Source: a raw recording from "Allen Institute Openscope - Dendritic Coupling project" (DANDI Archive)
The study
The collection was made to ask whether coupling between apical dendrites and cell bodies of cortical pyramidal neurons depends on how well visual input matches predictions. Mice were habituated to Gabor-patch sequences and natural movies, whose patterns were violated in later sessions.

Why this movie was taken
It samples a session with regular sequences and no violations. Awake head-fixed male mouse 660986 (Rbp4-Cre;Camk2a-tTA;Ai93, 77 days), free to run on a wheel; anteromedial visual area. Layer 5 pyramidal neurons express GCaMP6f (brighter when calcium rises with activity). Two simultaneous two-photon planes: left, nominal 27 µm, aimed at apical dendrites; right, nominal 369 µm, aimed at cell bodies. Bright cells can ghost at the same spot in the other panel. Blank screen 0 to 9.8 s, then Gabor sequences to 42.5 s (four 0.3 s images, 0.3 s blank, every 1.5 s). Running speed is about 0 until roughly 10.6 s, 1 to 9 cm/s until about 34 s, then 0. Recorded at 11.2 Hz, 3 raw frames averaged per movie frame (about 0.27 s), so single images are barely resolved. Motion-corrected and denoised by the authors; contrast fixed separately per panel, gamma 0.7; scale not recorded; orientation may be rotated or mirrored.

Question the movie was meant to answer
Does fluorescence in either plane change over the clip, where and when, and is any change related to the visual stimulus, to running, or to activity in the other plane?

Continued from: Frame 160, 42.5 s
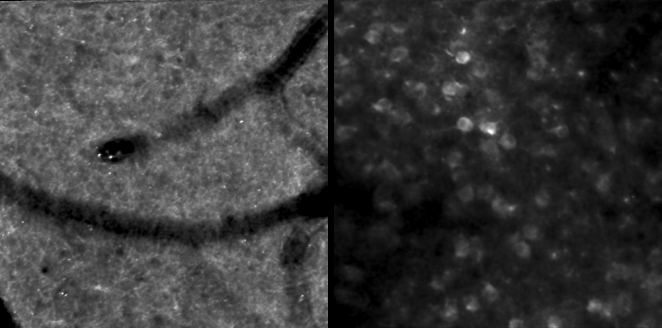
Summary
Layer 5 pyramidal neurons receive input on deep basal dendrites and superficial apical tufts. Back-propagating spikes and tuft calcium spikes can link the two ends, and GCaMP6f reports the resulting calcium with a delay. Here activity was cell-specific and passed from neuron to neuron. With a blank screen and a still mouse, single somata and dendrite sets already flashed (1.9 to 9.4 s). At 10.2 to 10.4 s, just after the first Gabors and at the edge of running, one neuron saturated with its basal dendrites and a broad set of branches, while about 20 other cells and the neuropil also rose. Its branches had largely faded by 11.5 s while its soma stayed loaded; it repeated this at 31.0 to 31.8 s. A second neuron engaged soma and branches at 20.9 to 21.9 s. Short branches around the pit lit with one soma at 26.8, 27.6, 33.2 and 37.7 s. Activity stayed dense until about 34 s, then thinned.

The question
Mostly answered. Both planes change, in brief events. Coupling is best supported by branch sets that return with the same deep cell: the burst neuron (twice), the pit branches (four times) and the vessel-fork branches with a far-edge structure (10.4, 18.5, 20.1, 33.5, 38.0, 41.5 s). The last two pairs occur in running and in stillness. Coupling is not one to one: many somatic flares lack branches (6.2, 14.2, 41.2 s), and some branches lack a soma (1.9, 36.1 s), though partners may lie outside either plane. In primary visual cortex about 40% of somatic events fade before the distal tuft, and running raises activity without changing coupling (PMC6974354).

Activity follows running more than Gabors: about 13 of 156 cell-like spots are raised at a time during running, against 1 to 2 while still, both before Gabors and while they continue. In another session of this mouse the rise begins before the Gabors, with running; in a different mouse that stayed still, Gabor onset brings no jump. This is association, with some depth shift. No locking to the 1.5 s cycle is visible, but the test is weak. Discs matching soma positions are probably ghosts. Order between tuft and soma is unresolved.

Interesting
One soma near the lower edge flares at 23.5 and 24.4 s without superficial branches, and at 29.7 s, for longer, with long ones. Graded recruitment of a tuft by stronger firing would explain it, but overlapping cells could mimic it; confidence is moderate to low. Traced dendrites and faster imaging would decide.

Tuft calcium clears before somatic calcium in both bursts of one neuron and in the second neuron's burst. Thin-dendrite clearance probably explains this, exaggerated by somatic saturation. I am confident of the order, not the cause. Fit unsaturated decay times.

During running, superficial puncta roughly triple and vessels darken, with no measurable change in vessel width. Puncta fall back soon after the mouse stops, vessels only over several seconds. Tissue displacement and busier fine processes could both contribute. An inert structural marker and running bouts without Gabors would separate them.

